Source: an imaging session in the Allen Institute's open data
# Same picture, different cells: gaze and running decide who answers in primary visual cortex

A mouse is running on a disc while one familiar photograph flashes in front of it. Two neurons in its visual cortex answer the flashes. Then the eye jumps sideways by about an eighth of the pupil's width. Both neurons fall silent, and a third, which had ignored the photograph, responds vigorously. Over the next seconds the eye slides back and the first two return. Nothing on the screen has changed.

Complete handovers were uncommon among the recorded cells, but gaze mattered throughout this session. A few excitatory cells carried most of the picture signal, and about half of their apparent unreliability was predictable from where the eye pointed. They also lost about two-thirds of their response when the mouse stood still. The animal stopped for each reward and usually moved its eyes afterwards, so its own success kept rearranging what its cortex reported.

## The circuit and the experiment

Excitatory cells in layer 2/3 of primary visual cortex combine input from layer 4 and from their neighbours, and send the result to higher visual areas. Each responds to particular patterns in a small region of the retina, its receptive field. Local inhibitory cells keep most of them quiet most of the time.

Here 87 such cells, 175 µm deep, were imaged 31 times a second in a head-fixed, 105-day-old male mouse. They carried the calcium indicator GCaMP6f, which brightens briefly after spikes; wholly silent cells go undetected. Responses are given as percentage rises in fluorescence, and a "transient" is one clearly detectable rise. The glow of the surrounding fibres, called neuropil, has been subtracted, and with it most stray screen light.

For an hour, one of eight photographs flashed for 250 ms every 750 ms. The mouse earned water by licking when the picture changed. It knew these pictures from 14 earlier sessions, but this was the first day on which flashes were occasionally omitted. Five minutes of grey screen came before and after the task, and ten repeats of a 30-second film ended the session.

The mouse ran during 76% of flashes, typically at 35 cm/s. In roughly the first half hour it caught 92 of 116 changes (79%) and licked at 4 of 18 sham changes. Afterwards it caught only 29 of 163 (18%) and took several long rests. All measurements below come from this one session; other work is cited as such.

## 1. Eleven cells carry most of the picture signal

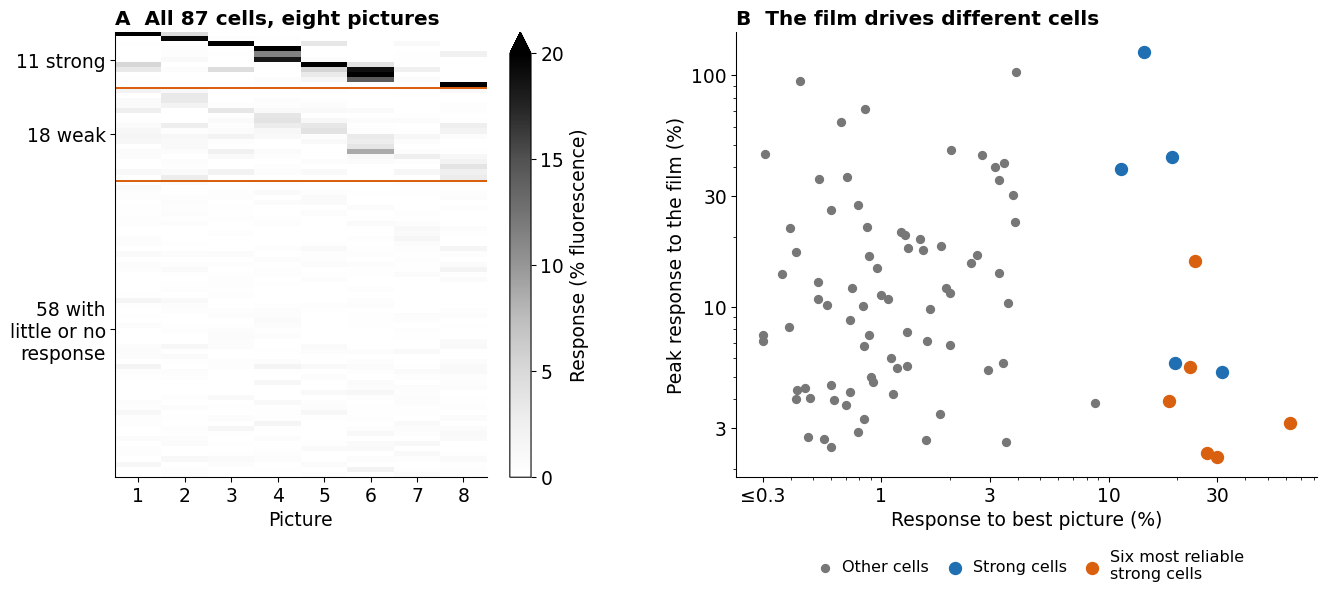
Twenty-nine cells responded consistently to at least one picture with a rise above 2%, against fewer than one on average with the timing scrambled. The top eleven had mean responses of 11 to 63% (panel A). These "strong cells" were highly selective: their second-best picture typically gave only 11% of the best response. They produced 58% of all transients in the task, while a typical other cell produced about 20 in the whole hour.

From a single flash, the 11 most responsive cells identified the picture 79% of the time on held-out trials. All 87 together reached 84% and the remaining 76 reached 52%, where chance is 12.5%.

The quiet cells were capable of much more. The film, watched with a pupil about a fifth wider, drove repeatable peaks above 10% in 33 cells, and 21 of these had shown little or no response to the pictures (panel B). Two cells, almost silent through the hour of the task, each produced dozens of transients in five minutes of film. Conversely, six strong cells answered 81 to 99% of the flashes of their picture during running, yet five of them produced no transient in the film. Across cells, picture and film responses were unrelated (rank correlation 0.04).

Sparse coding of natural images is well established (Yoshida and Ohki, 2020, PMC7018721), and familiar images recruit fewer cells than novel ones (Garrett and colleagues, 2020, PMC7043888). The probable mechanism is a high threshold that is crossed only when the stimulus closely fits the receptive field. A cell that demanding should also care where the picture falls.

## 2. Eye position explains half the variability of the strong cells

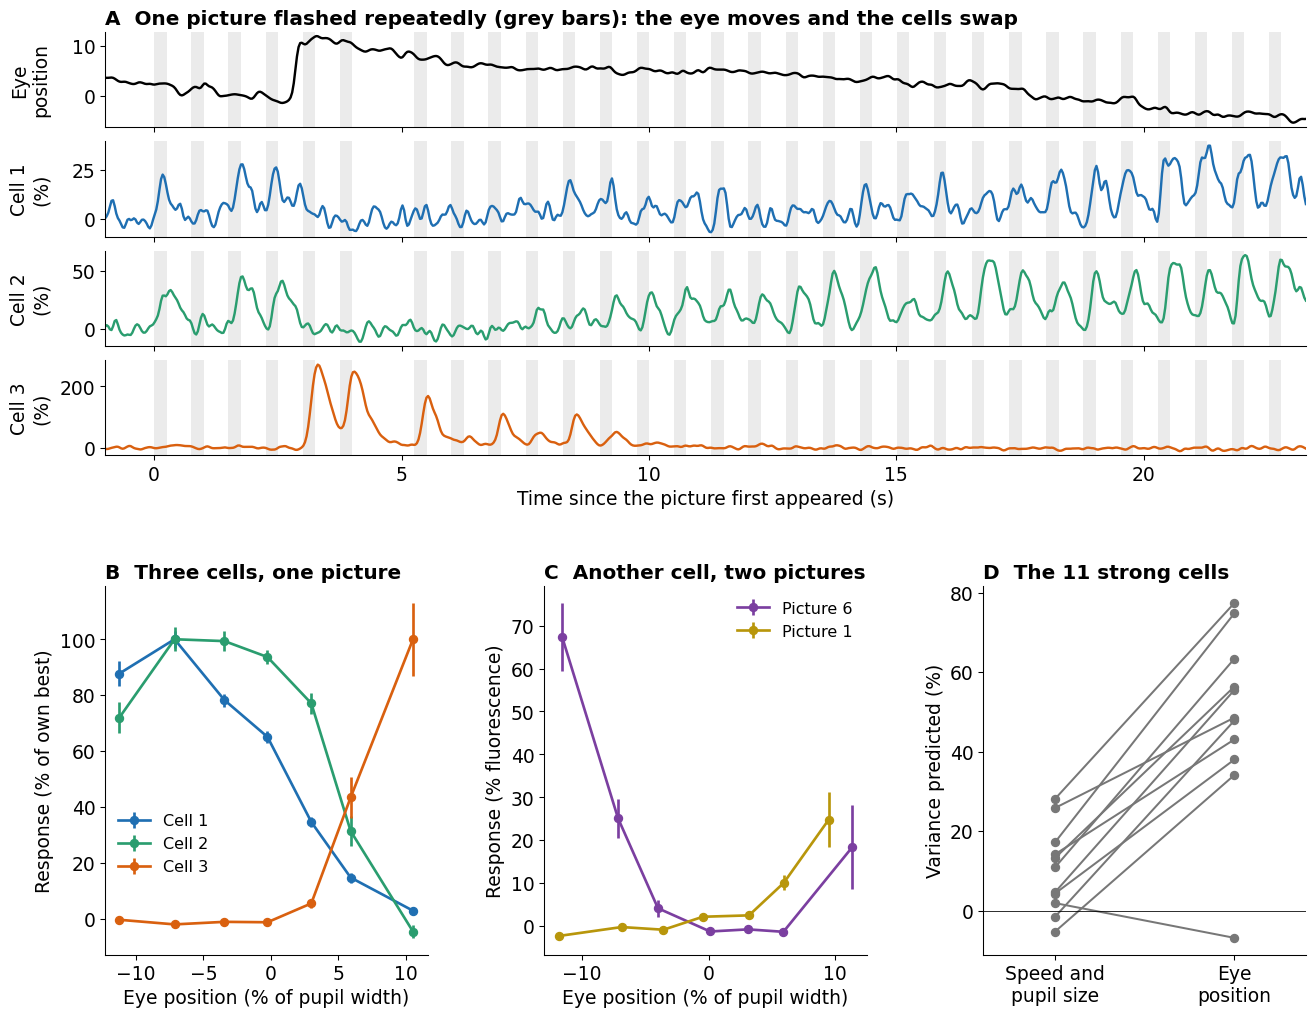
The eye made about 390 sideways jumps, or saccades, during the task, and drifted slowly between them. A typical saccade covered an eighth of the pupil's width. That is probably a few degrees, although the eye camera was not calibrated in angle.

Panel A shows the handover described at the start, chosen as a clear example. Panel B shows the same three cells over all 367 repeats of that picture seen while running. Across a shift of about a sixth of the pupil's width, the first cell's response fell from 42% to 1%, while the third cell's rose from nothing to 78%.

One strong cell gave way to another after only 14 of 161 saccades made while running, partly because just two pictures had several strong cells. The six most reliable cells kept at least half their best response over a range wider than a typical saccade. Four others responded well only near one end of the eye's travel.

During running, eye position predicted a median 49% of the flash-to-flash variance in a strong cell's response, on held-out trials (panel D). Running speed and pupil size together predicted 11%. Ten of the 11 cells depended on gaze, with 34 to 77% of their variance explained. In all ten the effect survived allowance for speed, pupil, brain movement, time in the session and number of repeats. Twelve of the 18 weakly responsive cells also varied with gaze.

Gaze even created the appearance of coupling between cells. The first two cells, about half the imaged field apart, fluctuated together with a correlation of 0.62. With eye position accounted for, this fell to 0.11. The apparent antagonism between the first and third cells shrank from −0.51 to −0.04.

Two mechanisms could do this. A signal about the eye's position could turn each cell's gain up or down, or the eye could simply slide different parts of the photograph across the receptive field. A gain signal should favour the same eye position for every picture. Three strong cells did keep their preferred direction across two pictures. But the cell in panel C responded best to one picture with the eye at one extreme, and to another picture with the eye at the opposite extreme. The most strongly driven cell of all also reversed its preferred direction between two pictures. This favours the retinal explanation, though receptive fields were not mapped.

A recent preprint reaches a similar conclusion for central vision in marmosets (PMC13738441). Mice have far coarser sight, yet here too a cell's "favourite picture" meant that picture seen from particular eye positions.

## 3. Running acts almost as a switch

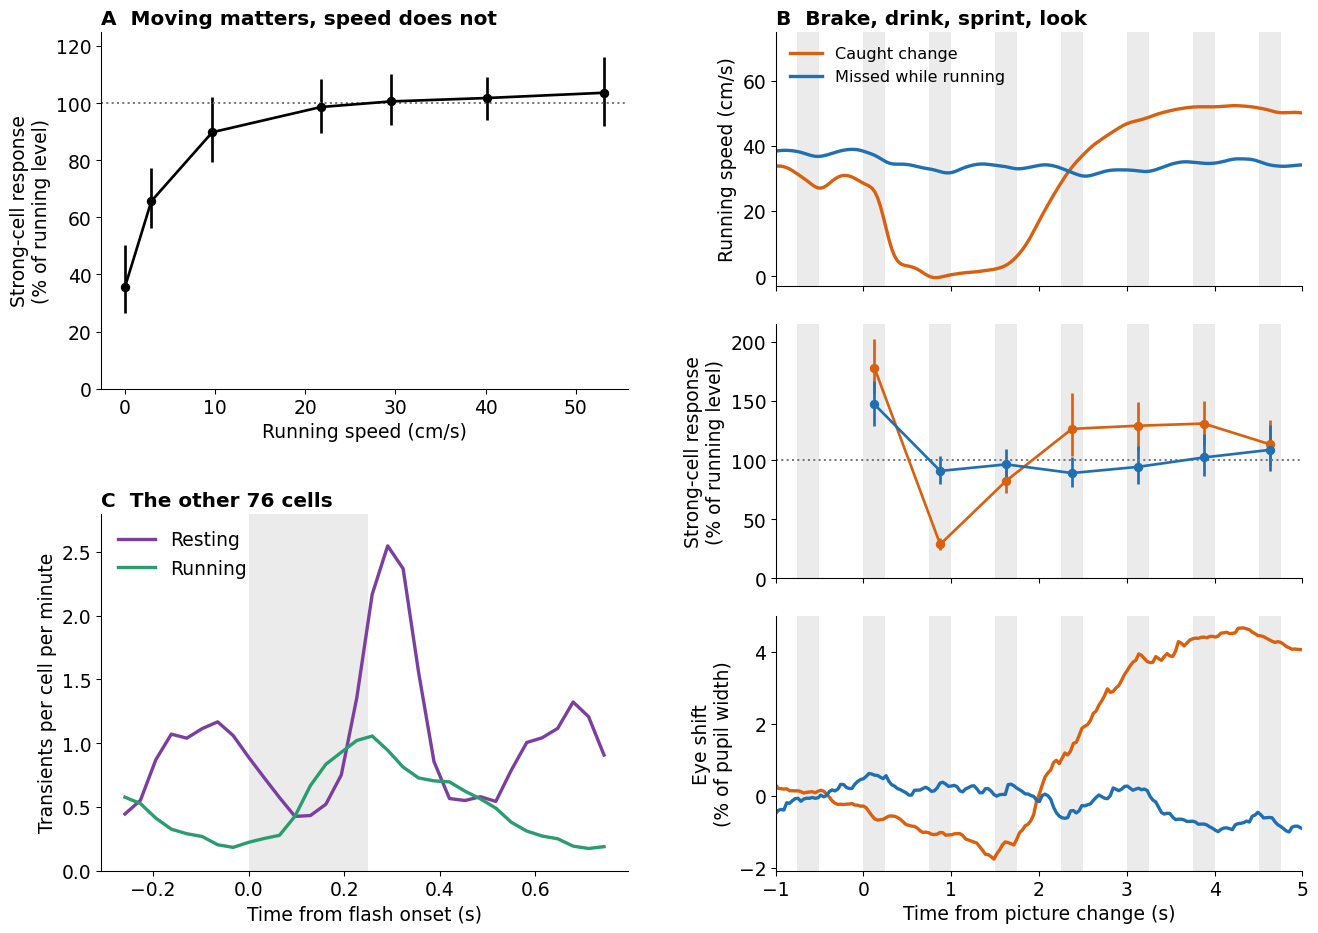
With eye position matched, the strong cells of the stationary mouse gave 36% of their running response (panel A; error bars are 95% intervals). They gave 66% at about 3 cm/s and 90% at 10 cm/s, speeds the mouse passed through but did not hold. From about 20 to over 50 cm/s their average response was flat. Ten of the 11 cells weakened when the mouse stopped, and one grew stronger.

The picture signal suffered accordingly. The population identified a repeated picture 90% of the time during running, and 49% of the time during rests of three seconds or more. A readout trained only on stationary flashes did no better.

Arousal, as the pupil reports it, did not account for this. During brief stops without licking, the pupil was as wide as during running, yet responses fell to 37%. Within running, an 18% difference in pupil diameter, mostly a slow widening over the hour, made no detectable difference once gaze was matched. A shift of focus is also unlikely, since the strong cells' baseline brightness changed by about 2% or less. Picking cells in a mostly running mouse may exaggerate the effect, but cells picked for their responses at rest still gave only 54% of their running response on other resting trials.

Running is known to raise visual gain. One proposal is that acetylcholine recruits VIP interneurons, which inhibit other inhibitory cells and so release the excitatory ones. That account is disputed, because all the main inhibitory classes can become more active during running, and neuromodulators may act on excitatory cells directly (Pakan and colleagues, 2016, PMC5030095). This session cannot choose between them. It does suggest a mechanism that saturates well below top speed and lets go within about a second.

## 4. Each success briefly dims the picture signal

A caught change set off a stereotyped sequence (panel B above). The strong cells began responding about 90 ms after the picture appeared. Activity between 65 and 130 ms already identified it on 69% of these trials. The mouse then braked, halving its speed by 0.29 s, and first licked at 0.55 s. Its decision therefore showed in its legs a quarter of a second before its tongue reached the spout.

It stood for about 1.4 s to drink while its pupil narrowed by 4%, then sprinted off at about 50 cm/s. After 68% of catches the eye jumped in one particular direction between 1.5 and 4.5 s after the change, against 5% in the three seconds before it. The jump needed no reward: it also followed 45 of 52 restarts from stops without water or licking, though only a third of those after unrewarded licks.

The second flash of the picture arrived during the drink, and the strong cells gave just 29% of their usual response. The population identified that flash only 62% of the time. This looks like powerful adaptation to a repeated picture. But when the mouse missed the change and kept running, the same second flash drew 91% of the usual response and was identified 88% of the time.

Stopping is the most economical explanation, since stops with no reward and no licking were nearly as effective. Stops for unrewarded licks left about half the response, so some added effect of drinking remains possible. The saccade that followed could then hand the picture to other cells. A neuron that fires about three seconds after rewards, like the third cell in the gaze example, need not know anything about reward.

## 5. At rest, a few quiet cells wake and the flash interrupts them

Taken together, the other 76 cells behaved in the opposite way to the strong ones (panel C above). Just before each flash they produced 0.26 transients per cell per minute during running, and 1.08 during rest. The rests came late, when background activity was higher anyway, and against running in the same half hour the rise was threefold. Only about a dozen cells were clearly more active at rest, and five supplied roughly 70% of the rise.

The first effect of a flash also changed sign. During running, it lifted the 76 cells to 0.73 transients per minute between 80 and 220 ms after onset. During rest, it cut them to 0.50. A burst came as the picture disappeared, peaking near 300 ms and averaging 1.84. Then came a second lull, and activity recovered before the next flash.

The dip and burst appeared in all four main rest periods, and the neuropil followed a similar course. They are properties of the pooled population: single cells fired too rarely to establish the dip cell by cell.

My guess is that a flash arriving in the resting cortex mainly recruits inhibition, and that the burst is a rebound from it. The burst could also be a response to the picture's disappearance, since every flash had the same length. The rise before the next flash resembles anticipation, but recovery of spontaneous firing would suffice. When the flashes ended for good and the mouse rested before a grey screen, these cells settled at almost the same rate, 1.05 per minute.

## 6. Changes are amplified, and missed changes are still represented

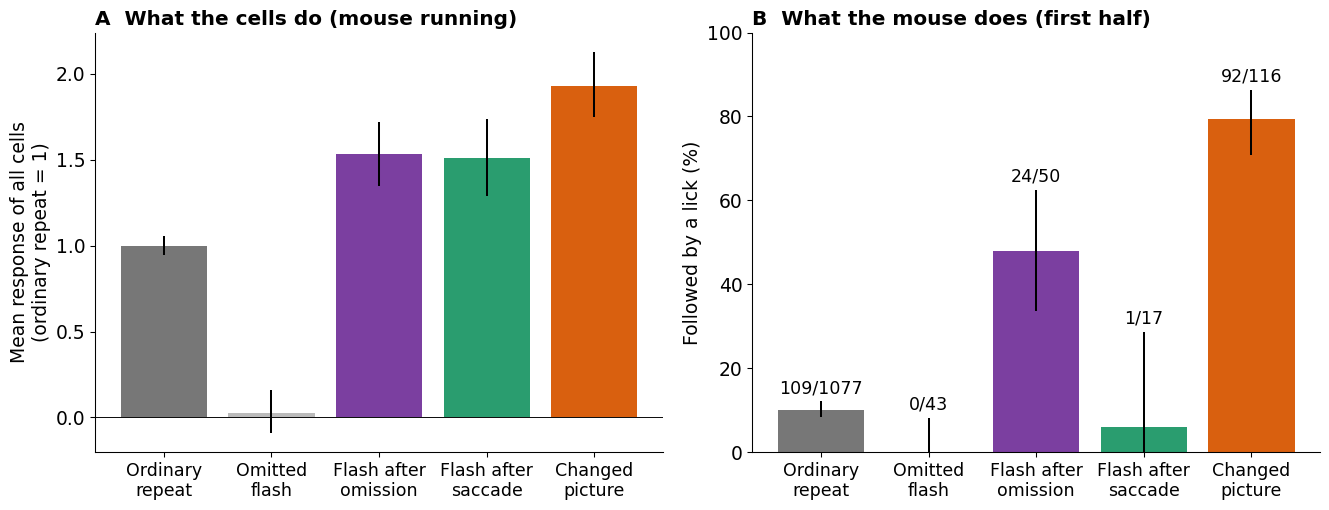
During running, a changed picture drove the population 1.9 times as strongly as an ordinary repeat (panel A). Nearly all the excess was gone by the second flash. The six most reliable cells gained only 29% at a change and showed no further fading over ten or more repeats. The other five strong cells responded 1.6 to 3.7 times as strongly as usual. So some cells steadily reported what was present, while others emphasised its arrival. The indicator exaggerates bursts, which may sharpen this contrast.

Caught changes evoked 2.2 times the repeat response, and changes missed while running evoked 1.5 times. A difference remained after allowing for picture, time, speed, pupil and gaze (p = 0.007), although the corresponding difference in the neuropil did not. It could reflect a stronger signal prompting the lick, or feedback from a movement already under way. Before the change, neither pupil size nor mean activity foretold a catch during the working half hour, though the mouse ran slightly slower before catches.

Picture identity was not what failed. The cells identified the changed picture on 95% of misses during running and 91% of catches. Late in the hour, when the mouse had nearly stopped working, the strong cells still averaged about 90% of their usual running response. The collapse in performance probably arose in motivation or in circuits downstream.

## 7. A skipped flash partly imitates a change, and saccades excite cells by themselves

The first omissions of this mouse's life drew no population response during running, and no detectable dilation of the pupil. Across all 178 omissions, no cell rose significantly above its level just beforehand. During rest the neuropil did climb by 1.5% through the long gap, but that estimate comes from 20 omissions and fits the recovery of background activity described above.

The flash after an omission evoked 1.5 times the usual response. One cell responded several times as strongly, and without it the increase was 1.3-fold. The mouse behaved to match (panel B). While working, and counting only moments when it was not already licking or drinking, it licked at none of 43 omissions but at 24 of the 50 flashes that followed one. Its habits on ordinary repeats predicted about six.

Other mice on this task make the same error, and a model built on short-term synaptic depression reproduces it (Hu and colleagues, 2021, PMC8480767). In that account, repeated use weakens the synapses carrying the current picture. A different picture arrives through fresh synapses, and a longer pause lets the used ones recover. One result here is less supportive: responses after omissions were not detectably larger when the mouse licked than when it did not.

After a saccade in the grey gap, the unchanged picture also evoked 1.5 times the usual response (103 flashes; 95% interval 1.3 to 1.7). By the next flash this was back to 1.1. Accelerating without a saccade also gave only 1.1. The eye may have moved the picture onto fresh synapses, but saccades needed no picture to excite this cortex. During the long grey periods, 44 saccades made while running brightened the average cell by 0.4%, against 0.6% for an ordinary flash. That could supply roughly half the boost. A likely source is the pulvinar, a thalamic nucleus known to send mouse visual cortex a non-visual saccade signal (Miura and Scanziani, 2022, PMC9534749).

The mouse licked at just 1 of the 17 flashes after saccades that came while it was ready to respond, no more often than at ordinary repeats. That sample is small, and the neural boost within it was uncertain. Later circuits may discount activity caused by the animal's own eye movements, but that is a guess.

## What this patch of cortex does

In this mouse, layer 2/3 described familiar pictures through a few very selective cells that seemed tied to the retinal image. Running made those cells loud and some of their neighbours quiet, and recent history raised their response when the input was fresh. Even after 14 sessions with the same photographs, most strong cells depended on gaze. A readout trained with the eye to one side identified 87% of pictures there, but only 58% with the eye to the other side. Any circuit reading these cells must treat those different patterns as the same picture.

